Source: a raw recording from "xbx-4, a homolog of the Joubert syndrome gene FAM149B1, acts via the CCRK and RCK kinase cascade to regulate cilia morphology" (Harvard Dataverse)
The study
The authors filmed GFP-tagged XBX-4, the worm homolog of the Joubert syndrome protein FAM149B1, in sensory cilia of live wild-type worms and dyf-18 mutants (DYF-18 is the worm CCRK kinase), and made kymographs and particle velocity measurements.

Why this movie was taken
It is one of many recordings collected for kymographs. The deposit also includes movies filed as not moving or discarded, so movement should not be assumed. It shows a live worm tail, imaged at the phasmid cilia. Genotype is uncertain: the original file name is said to read wild type, but the authors filed it with dyf-18 mutants. Grey is XBX-4::GFP, inferred to be driven by the xbx-4 promoter; dendrites and autofluorescence may also appear. Single plane, one channel, 370 frames, 0.301 s apart (0 to 111.0 s), 512 x 512 px, 0.133 µm per pixel. No stimulus is recorded; age, immobilisation and body orientation are unknown. Contrast is fixed with gamma 0.5, bright spots may clip, and bleaching is uncorrected. The stack was probably motion-aligned, so shifting black edges and whole-image jumps or rotations can be artefacts.

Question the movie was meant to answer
Does XBX-4::GFP move along the phasmid cilia in this animal, and if so, in which direction and how fast?

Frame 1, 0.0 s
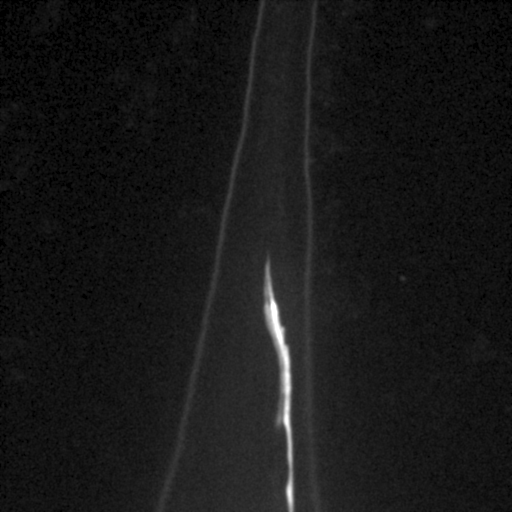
The phasmid is a chemosensory organ in which PHA and PHB neurons on each side send dendrites back toward the tail, each ending in a cilium. Intraflagellar transport (IFT) builds and maintains these cilia: kinesin-II and OSM-3 carry trains toward the tip, and dynein returns them. The movie tests whether XBX-4 travels with such trains, and whether this depends on DYF-18, a CCRK kinase whose loss lengthens worm cilia in other work (PMC9391949).

XBX-4::GFP already fills one phasmid bundle, with the tapered end pointing toward the narrowing tail, so that end is probably distal. The signal is strongest along a thick stretch in which at least two strands run side by side, probably the PHA and PHB cilia, and fades where a thinner tip extends. At the other end one strand stops abruptly while another continues as a thin process, presumably a dendrite.

From that end to the tip the bundle spans about 23 µm, whereas wild-type phasmid cilia are usually about 8 µm (PMC11043347). The cilia may be abnormally long, as could fit a dyf-18 mutant, or the bright stretch may include distal dendrite, since nothing marks the ciliary base. No discrete particles stand out against this dense signal, and one frame cannot show movement.

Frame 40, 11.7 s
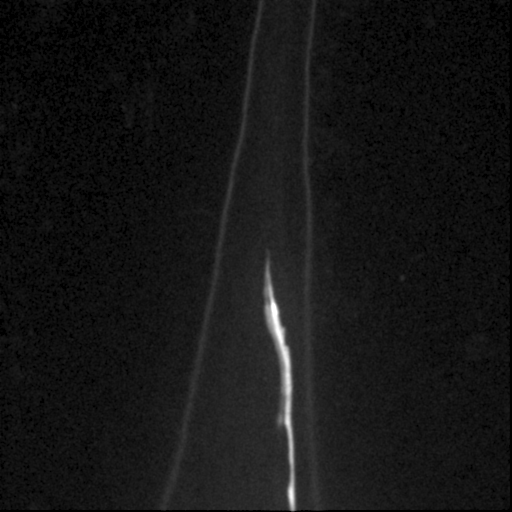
The XBX-4::GFP in this phasmid bundle keeps its distribution over these 12 s while its brightness falls by about 10 to 15%, and more in the shorter strand's stub. The tapered tip, the brightest distal stretch and the abrupt end of that strand all keep their places relative to one another, with only a slight shift of the whole tail. The swelling on the presumed dendrite also stays put, so it is more likely a local enlargement or a stationary pool than cargo in transit.

In wild-type worm cilia, anterograde IFT runs at about 0.75 µm/s in the middle segment and 1.2 to 1.3 µm/s in the distal segment (PMC3112216), so a train could travel about 9 to 15 µm in this interval. The fixed bright patches are therefore not single trains moving at that speed. No frequent moving packet carrying about a twentieth or more of the thick bundle's local signal is present either. XBX-4 may be largely anchored or slowly exchanging here, but a flow of smaller trains in both directions could keep the same pattern, so transport is neither shown nor excluded.

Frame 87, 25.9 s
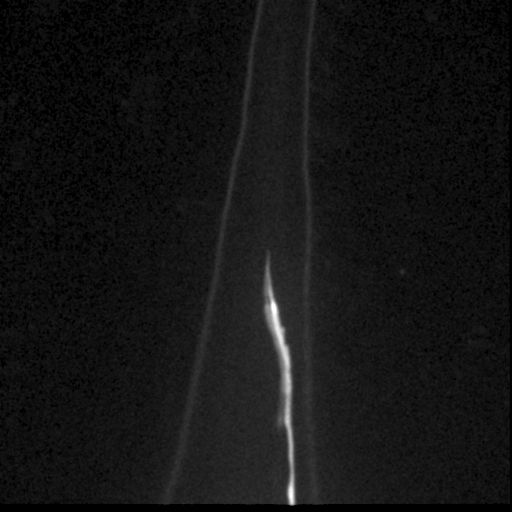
The phasmid neurons hold their XBX-4::GFP pool in the same layout for another 14 s, although the whole bundle fades by roughly another 15 to 20%. The tapered tip, the brightest distal stretch, the end of the shorter strand and the swelling on the presumed dendrite keep their spacing, and no patch advances or retreats along the bundle. The stub of the shorter strand fades slightly more than the rest, by about a quarter, and the tip least, so a slow focus drift probably adds to bleaching; nothing indicates protein leaving one strand. A speck outside the worm shifts by about 0.8 µm while the bundle stays in place, so the animal probably slipped slightly and alignment removed the motion.

The distal tip stays thin and dim, so XBX-4 is not visibly piling up there. In other worm cilia, loss of dynein-driven return leaves IFT proteins accumulated in short cilia (PMC3112216). The absence of a pile-up here is compatible with balanced traffic, but equally with XBX-4 that is largely immobile or barely enters the tip.

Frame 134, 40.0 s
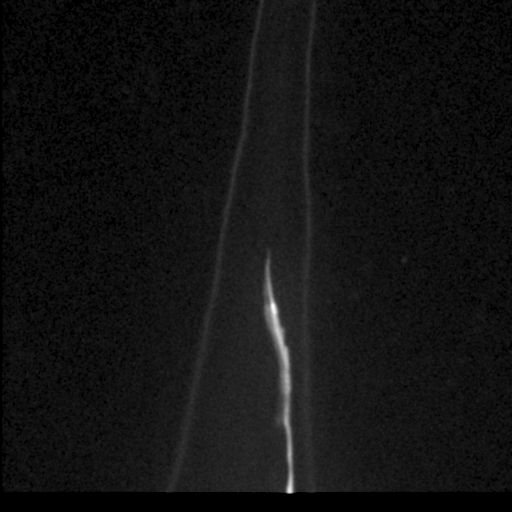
XBX-4::GFP keeps its place along this phasmid bundle for another 14 s while the signal fades markedly. The tapered tip, the brightest distal stretch, the bend and the stub of the shorter strand keep their spacing, and no patch can be followed along either strand. Brightness fluctuations in the thin tip drift toward its end slightly more than back, but too weakly to trace any one train.

The fading is uneven: the thick stretch loses about a quarter of its signal and the stub about a third, but the tip only about a seventh and the presumed dendrite a fifth. Bleaching alone should dim every part by about the same fraction, so the thick stretch and stub are probably also drifting out of focus. Export from the cilia is less likely, because the stub and bundle dim without the dendrite brightening.

The worm itself creeps headward by about 1.4 µm: the speck outside it and the frame's cropped edge shift by matching amounts, supporting the earlier idea that alignment removes slippage. The crop now cuts into the dendritic swelling, so its apparent shortening is not biological. A dense stream of small IFT trains remains possible.

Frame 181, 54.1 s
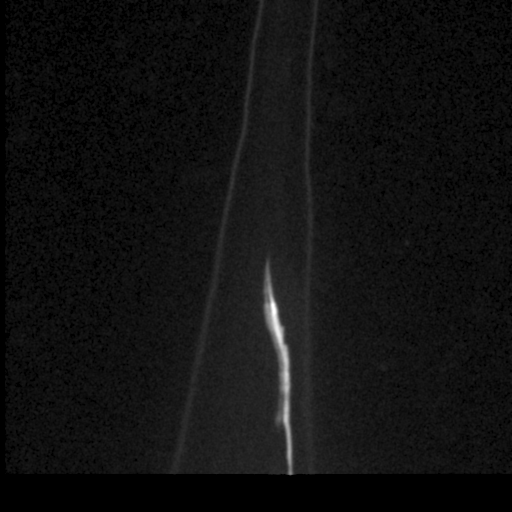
The phasmid bundle still shows no resolved XBX-4::GFP movement: the brightest distal stretch, the bend and the end of the shorter strand keep their positions relative to one another. What changes is the plane being imaged. The thick bundle goes on dimming until about 46 s, then brightens by some 40% in two abrupt steps by 49 s, and the shorter strand's stub becomes about three times brighter and separates clearly from its neighbour. At the same time the thin tip dims by about a fifth and its visible end recedes by roughly 1 µm.

The focal plane probably moved, since the speck outside the worm blurs at the same moment. Protein could not be added along a whole bundle within a few frames, true shortening would require very rapid axoneme disassembly, and an incoming train would not sharpen the whole stub at once. The change does not fully persist: by 54 s the stub has lost about a third of its new brightness and the tip has regained about half its lost length. The return of brightness also shows that much of the earlier fading was defocus.

The worm has slipped about 2.5 µm further headward, so the crop now hides the dendritic swelling. Small, fast trains within the dense pool remain possible.

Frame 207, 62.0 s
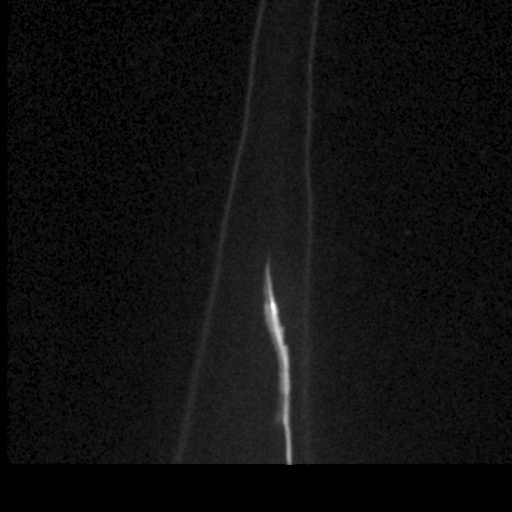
The phasmid bundle still holds its XBX-4::GFP in place: over these 8 s the brightest distal stretch, the bend and the stub of the shorter strand keep their spacing, and no single patch can be followed toward the tip or the dendrite.

The shorter strand's stub loses about a third of its brightness and softens again, and the thick bundle fades by about 15%, while the tip keeps nearly the same brightness and length. This continues the partial reversal of the jump at 46 to 49 s and supports a focus drift in which the stub leaves the plane first. XBX-4 moving from stub to tip would be an alternative, but the tip gains no signal and none is seen crossing the bundle between them.

The worm slips headward by another 1.3 µm or so, matching the shift of the outside speck. Since the frames after the jump, fluctuations in the thin tip again favour the tipward direction a little, which could reflect anterograde IFT, but no one track is clear enough to time. Small trains hidden in the dense pool remain unresolved.

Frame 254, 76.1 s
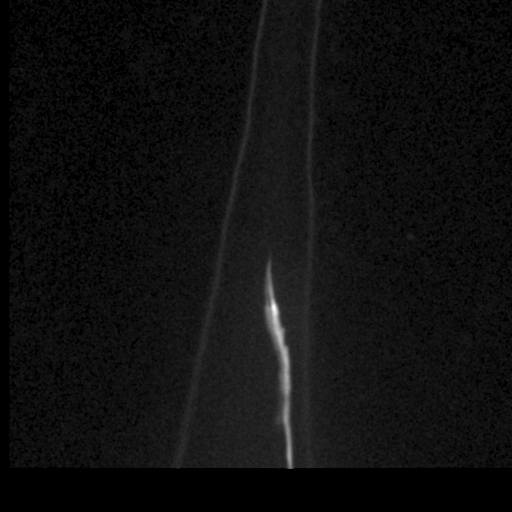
The phasmid neurons keep their XBX-4::GFP in the same arrangement for another 14 s. The brightest distal stretch, the bend and the shorter strand's stub hold their spacing, and no patch can be followed toward the tip or the dendrite. Most of the visible protein therefore still behaves as a standing pool, either anchored in place or replenished evenly by trains too small to resolve here. The thin tip keeps its weak tipward bias in brightness fluctuations, still without a track that can be followed with confidence.

What changes is the worm's motion: it slips headward by about 0.8 µm until roughly 70 s, then reverses and moves tailward by about 1.4 µm by 76 s, most of it in the last second, with the outside speck and the crop edge following together. A reversal suggests weak body-muscle activity or elastic recoil in an incompletely immobilised animal more than steady drift.

The tip keeps its length and the stub remains faint through this reversal, so sliding along the body axis by itself does not change which strands are in focus.

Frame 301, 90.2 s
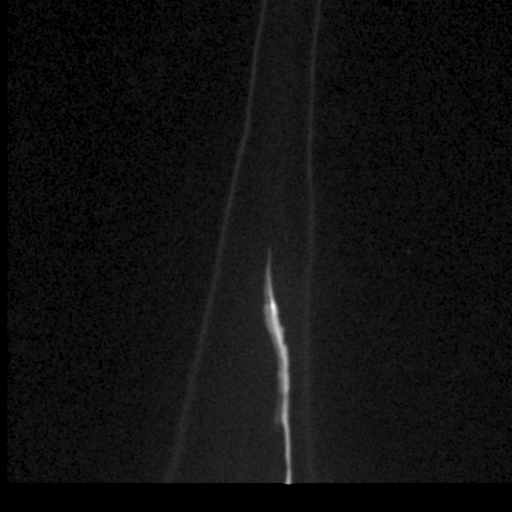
The phasmid neurons keep their standing XBX-4::GFP pool through another 14 s. The brightest distal stretch, the bend and the stub hold their spacing, and no patch in the thick bundle travels in either direction. A large cargo cluster moving at ordinary IFT speed should have crossed much of the bundle, so none of the resolvable signal behaves that way. Trains carrying only a few percent of the local signal could still pass unseen.

The worm jerks tailward by about 2 µm, nearly all of it within little more than a second just before 77.5 s, and then nearly holds still. This brief burst fits a small muscle contraction or release better than slow drift. It also brings more of the presumed dendrite back into view, which is not growth.

During the jerk the whole thick bundle brightens by about 10 to 15% within two frames, while the speck outside the worm keeps its sharpness. The tail itself probably moved up or down into the focal plane, as too sudden and too uniform a gain rules out delivery of new XBX-4. The shorter strand's stub then looks clearer and the faint tip becomes visible nearly half a micrometre further out, which again fits a changed position in depth better than growth.

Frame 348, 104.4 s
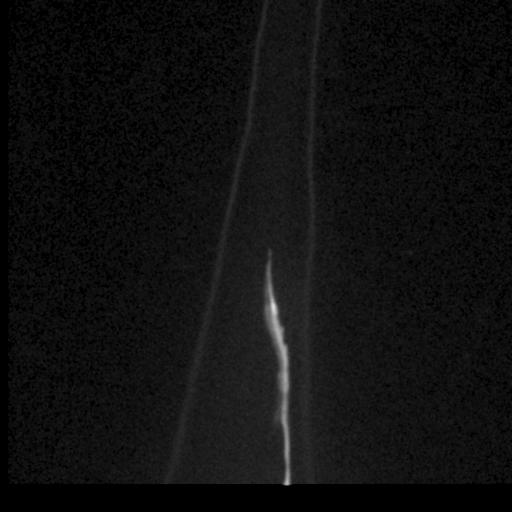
The thin tip now shows the clearest sign of XBX-4 transport in this animal: between about 89 and 102 s several faint brighter features run along its inner part toward the end, at about 0.9 to 1.2 µm/s. The strongest, near 96 s, advances 2 to 3 µm in about 2.5 s. That speed resembles OSM-3-driven anterograde IFT in distal segments, about 1.2 to 1.3 µm/s in other work (PMC3112216), so some XBX-4 probably rides trains toward the tip. The features are weak and close together, and no comparably convincing series returns. A movement or focus artefact is less likely, because the outline of the worm shows no such drift.

In the thick bundle the brightest distal stretch, the bend and the shorter strand's stub hold their spacing, and no patch is resolved moving. A fixed pattern there need not mean that XBX-4 is anchored: the two presumed cilia overlap, and diffusing molecules or many small trains would leave the same steady profile. Recovery after local bleaching could separate binding from exchange.

The worm is nearly still, with the outside speck and crop edge shifting only about 0.2 µm, which is what allows such faint tracks to show.

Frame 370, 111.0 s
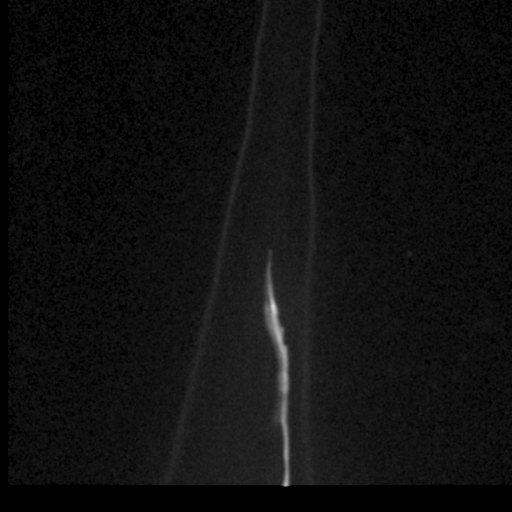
The phasmid neurons end the recording with their XBX-4::GFP pool arranged as before. Over these last 7 s the thin tip, the brightest distal stretch, the bend and the shorter strand's faint stub keep their spacing. No track in the tip can now be followed with confidence in either direction, though the interval is short and the bleached tip is noisy. The brightest stretch looks marginally dimmer at the end, within the range of focus flicker or bleaching, and the tail jitters by only about 0.2 µm.

Over 111 s, then, most visible XBX-4 behaves as a standing pool, probably bound, diffusing, or both. Fading does not measure exchange with the cell bodies, because if the whole neuron is bleached evenly, even rapid exchange leaves no refilled zone.

A small part of the pool probably does move: the faint features of about 89 to 102 s ran toward the tip at about 1 µm/s. No return traffic is resolved, and the thick bundle gives neither direction nor speed. With genotype and ciliary base uncertain, neither the scarcity of visible movement nor the bundle's length can be attributed to loss of DYF-18.

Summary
Phasmid neurons PHA and PHB sense chemicals through cilia at the ends of their dendrites. In other work, kinesin-driven IFT carries cargo toward the ciliary tip and dynein returns it. Here XBX-4::GFP fills a bundle of at least two strands, probably PHA and PHB, with a thin tip toward the tail end and a presumed dendrite continuing headward. From 0 to 111 s the pool keeps its layout: the tip tapers, the distal stretch stays brightest, and the bend and shorter strand's stub hold their spacing. Most XBX-4 therefore behaves as a standing pool, whether bound, diffusing or both. Within the thin tip, faint features run toward the end at about 1 µm/s, most clearly between 89 and 102 s. The bundle dims to less than half its starting brightness, as does the worm's outline, which fits bleaching, with defocus adding to the loss before 46 s. Between 46 and 49 s the bundle and stub brighten abruptly while the visible tip recedes by about 1 µm; the speck outside the worm blurs too, so the focal plane moved. The change partly reverses by 54 to 62 s. The worm slips headward until about 70 s, jerks tailward and slightly in depth around 75 to 78 s, then is nearly still. Alignment largely removes the in-plane motion.

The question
This movie gives a tentative, partial answer. In the thin distal tip, a kymograph of all 370 frames shows a tipward bias and several faint tracks at about 0.9 to 1.2 µm/s, best seen from 89 to 102 s, when the worm is still. The direction and speed fit anterograde IFT in distal segments, about 1.2 to 1.3 µm/s in other work (PMC3112216). The worm's outline and the background show no comparable bias, and the first 26 s show none that is clear. No return movement is resolved. In the thick, overlapping strands no train is resolved: frequent packets carrying about 5% or more of the local signal would have been visible, but smaller ones would not. So most XBX-4 is not visibly moving, while a minor part probably travels toward the tip. With genotype uncertain, this cannot be assigned to wild type or to loss of DYF-18.

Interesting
1. The bright bundle spans about 23 µm from tip to stub, against about 8 µm for usual wild-type phasmid cilia (PMC11043347). The cilia may be elongated, or XBX-4 may also fill distal dendrites. I favour neither; a transition-zone marker such as MKS-5 and genotyping would decide.

2. The thin tip stays dim throughout, without a bulge, yet it is where movement shows. Perhaps fewer strands and less standing protein reach it, so that passing trains stand out. I am confident of the taper, less so of the tracks, and unsure of the cause. Single-cell labelling with a membrane marker and an IFT protein in a second channel would test whether XBX-4 rides the trains.

3. A swelling on the presumed dendrite stays in place in the early frames (0 to 25.9 s), until cropping cuts into it. It could be a varicosity or a stationary XBX-4 store. I am fairly sure it is not cargo moving at ordinary speed, but unsure what it is; a cytosolic marker would distinguish extra volume from enrichment, and photobleaching would test turnover.

